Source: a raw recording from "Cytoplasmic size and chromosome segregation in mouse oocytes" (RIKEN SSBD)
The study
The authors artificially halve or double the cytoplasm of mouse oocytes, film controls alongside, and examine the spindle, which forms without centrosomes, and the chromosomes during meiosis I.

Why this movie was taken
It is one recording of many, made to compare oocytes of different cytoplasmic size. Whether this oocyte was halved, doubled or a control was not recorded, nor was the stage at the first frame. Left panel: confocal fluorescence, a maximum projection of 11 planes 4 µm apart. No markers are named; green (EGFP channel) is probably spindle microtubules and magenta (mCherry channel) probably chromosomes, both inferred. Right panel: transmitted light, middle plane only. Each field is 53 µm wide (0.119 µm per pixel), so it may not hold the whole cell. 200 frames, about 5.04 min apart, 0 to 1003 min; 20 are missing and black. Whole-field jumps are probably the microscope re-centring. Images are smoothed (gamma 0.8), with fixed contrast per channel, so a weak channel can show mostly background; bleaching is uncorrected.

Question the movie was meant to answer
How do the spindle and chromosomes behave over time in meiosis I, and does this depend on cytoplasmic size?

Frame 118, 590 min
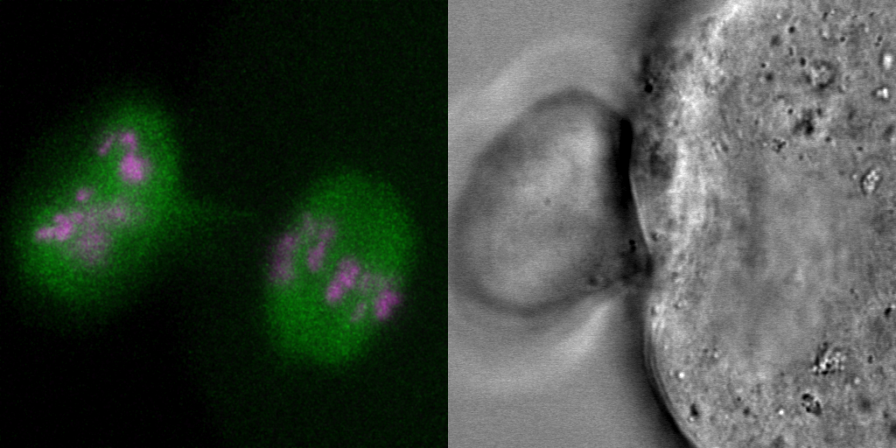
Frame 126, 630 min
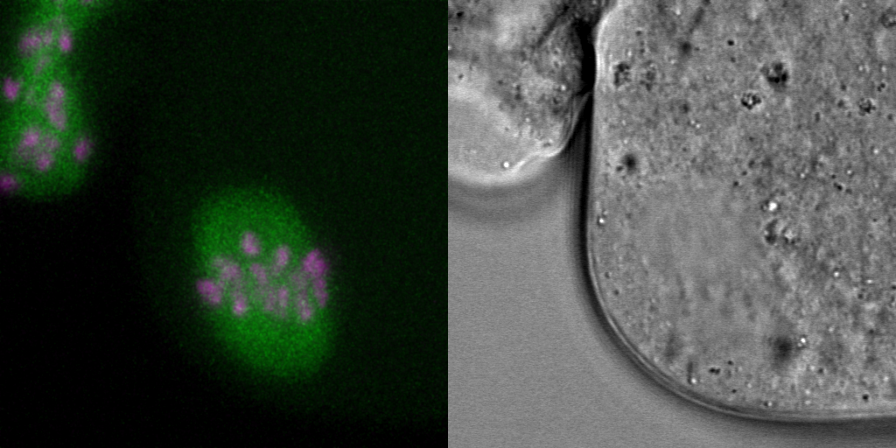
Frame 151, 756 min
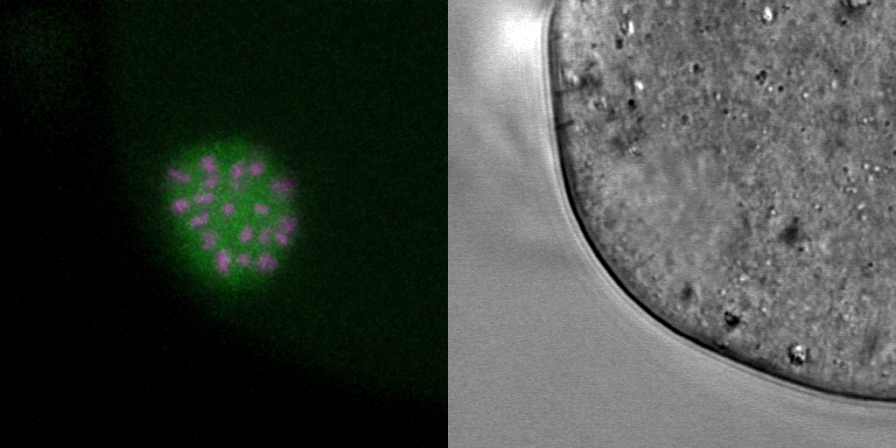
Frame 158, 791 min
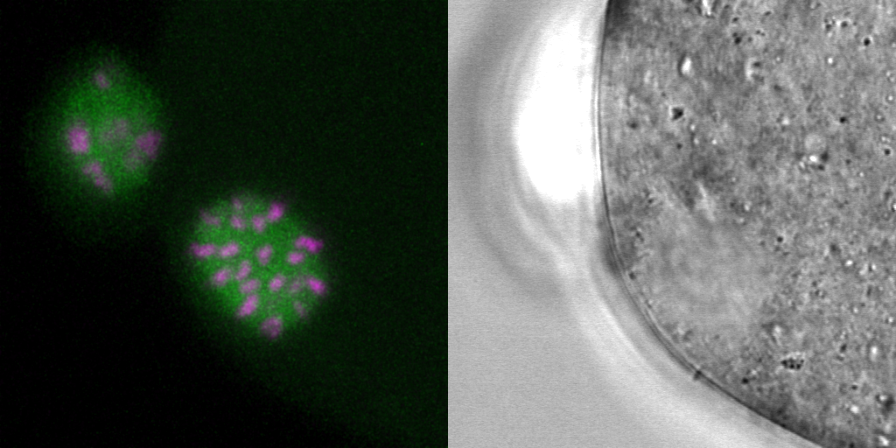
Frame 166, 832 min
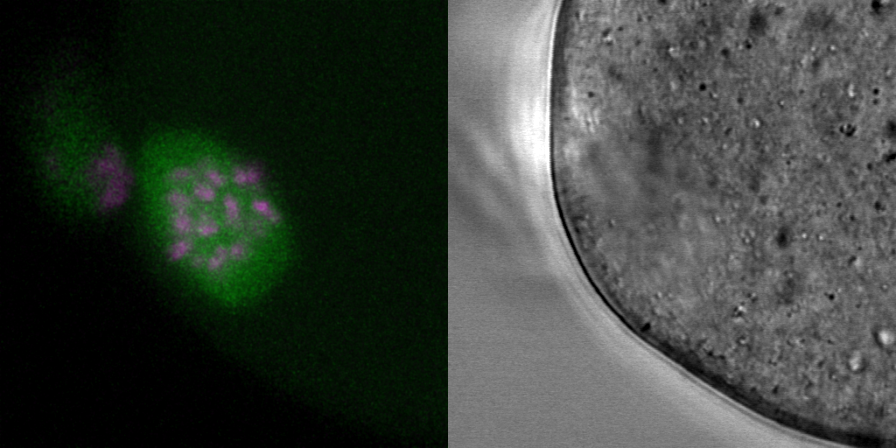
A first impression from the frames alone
The polar body gathers microtubules around condensed chromosomes but stays disordered for about 6 hours. Frames: the compact set opens between 570 and 600 min, separate bodies lie along a microtubule-rich band by 630 min, and around 791-801 min they ring a rounded mass. To 1003 min no nucleus, lasting plate or division is seen. Knowledge: the oocyte under the same history builds a barrel in tens of minutes. Inference: the polar body keeps M-phase activity but lacks pole-organising material, enough volume or proper chromosome attachment. This makes it a natural very small cytoplasm (about 22 µm across), directly relevant to the size question. Other recordings in the set also show microtubules around polar-body chromosomes, so this is not unique.

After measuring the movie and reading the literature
Polar body gathers microtubules; spindle order remains unclear
In three of three polar bodies followed, the condensed chromosomes lay along a body of probable microtubules, while the neighbouring egg mostly held its own across a spindle, but gaps and later contrary views leave open whether the polar body stays disordered for hours.

What is missing comes first. No z-stack, tubulin stain, kinase sensor or size class is available, and I did not compare polar-body outline with green axis. So neither lasting absence of a bipolar spindle nor its cause is shown.

What is seen: in the main movie the polar body's telophase half-spindle, chromatin across it at 87-88 degrees, is replaced by 590 min by a green body, probably microtubules, with separate chromatin pieces along it. From 590 to 665 min chromatin and green axes are parallel in 15 of 15 measured frames (0-14 degrees), while the egg in the same frames holds chromatin across its spindle (65-88). In L31 the polar body is parallel in 25 of 25 frames from 620 to 892 min, after 39 and 21 degrees at 600-610; green vanishes by 902 min, inferred to be lysis. In L22 it is 2-23 degrees in 7 of 7 separable frames, with its egg at 69-88. So an early chromatin-following phase occurs in 3 of 3 polar bodies. L24 shows none in sampled frames. I claim nothing beyond these three.

What goes against it: at 791-811 min the main polar body reads 77-89 degrees in 5 of 5 frames, compatible with a loose plate, though its chromatin is nearly round. Later angles scatter from 1 to 86. The same measure gives 3-36 degrees for the main egg at 791-822 min and 5-22 for L31's egg in 3 of 8 frames, so it misreads a tilted or cut spindle. L22 was seen for only half an hour. Only 1 of 3 polar bodies was followed to the end of filming.

Could the data format have made this? Partly. Maximum projection of planes 4 um apart can hide a tilted plate or merge layers, and the polar body is whole in only about 35 of 87 frames. It does not readily explain the difference between polar body and egg in the same frames, but their tilts can differ. In the early frames green fills much of a crescent-shaped cell, so squeezing may align both. Free reporter is unlikely but was not cleanly excluded.

Best reading: microtubules gather on condensed chromatin and initially take its shape. That chromosomes induce spindle formation is known (PMC3179692), as is first-polar-body degeneration (PMC10167372). What may be new is this time course in three first polar bodies; the source paper could not be opened, so absence from print is weak. Small volume, missing pole material and poor attachment remain untested.

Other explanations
1. A bipolar spindle forms later but is hidden by tilt, projection and gaps (about 0.3). For: 77-89 deg in 5 of 5 frames at 791-811 min, when the oocyte spindle also looks round. Against: L31 stays at 0-9 deg for about 4.5 h.
2. Confinement: a flattened, crescent-shaped polar body stretches microtubules and chromatin along its own long axis (about 0.45 as a contributor). For: the early green body fills much of the polar body. Against: scatter, not a plate, when it looks round at 968-1003 min. The test, comparing polar-body outline axis with green axis, was not run.
3. Early degeneration (about 0.3 as a contributor). For: L31 chromatin thins and green disappears by 902 min. Against: main polar body looks round and smooth at 968-1003 min.
4. Mostly free reporter (about 0.1). Against: bright core inside a dimmer body by eye. My box percentiles mix polar body and background, and the 'shell' lies partly outside the cell, so no clean core-to-cytoplasm ratio was obtained.
5. Small volume or missing pole material, the reader's view: untestable here. Contributors are not exclusive.

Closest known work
Nearest opened: PMC3179692 (passages read): chromosomes independently induce spindle formation in mouse eggs, and polar bodies are destined for apoptosis or degeneration. Same: microtubules assembled by chromosomes. Differs: in the egg; no passage found on a first-polar-body spindle. 
PMC7253481 (passages read): same laboratory; MII cytoplasm supports kinetochore-independent bipolarization. Differs: oocytes. 
PMC10167372 (passages read): most mouse first polar bodies said to be naturally apoptotic; spindle remnant with the second polar body. 
PMC12800424 (passages read): DNA-to-cytoplasm ratio in embryos. 
PMC8027822 and PMC5539348: tried, not in the open collection. 
What is left as new: only the live time course of chromatin-following microtubules in 3 first polar bodies.

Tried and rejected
Continuous 6-hour claim: rejected, about 35 of 87 frames are measurable. Ring at 791-801 min as a distinct stage: not accepted, both spindles look round then. Green decline as a time trend: not used, focus-dependent. Chromatin-to-green angle as proof of no spindle: rejected, since it gives 3-36 deg for the egg in 7 frames when tilted. Clean exclusion of free reporter: not achieved. Chromosome counting: not attempted in projection. L24: no polar body in sampled frames. Not run: polar-body outline against green axis, and polar-body volume against order; size class unrecorded, no z-stack. Not possible here: tubulin, pole and kinetochore stain, CDK1 sensor.

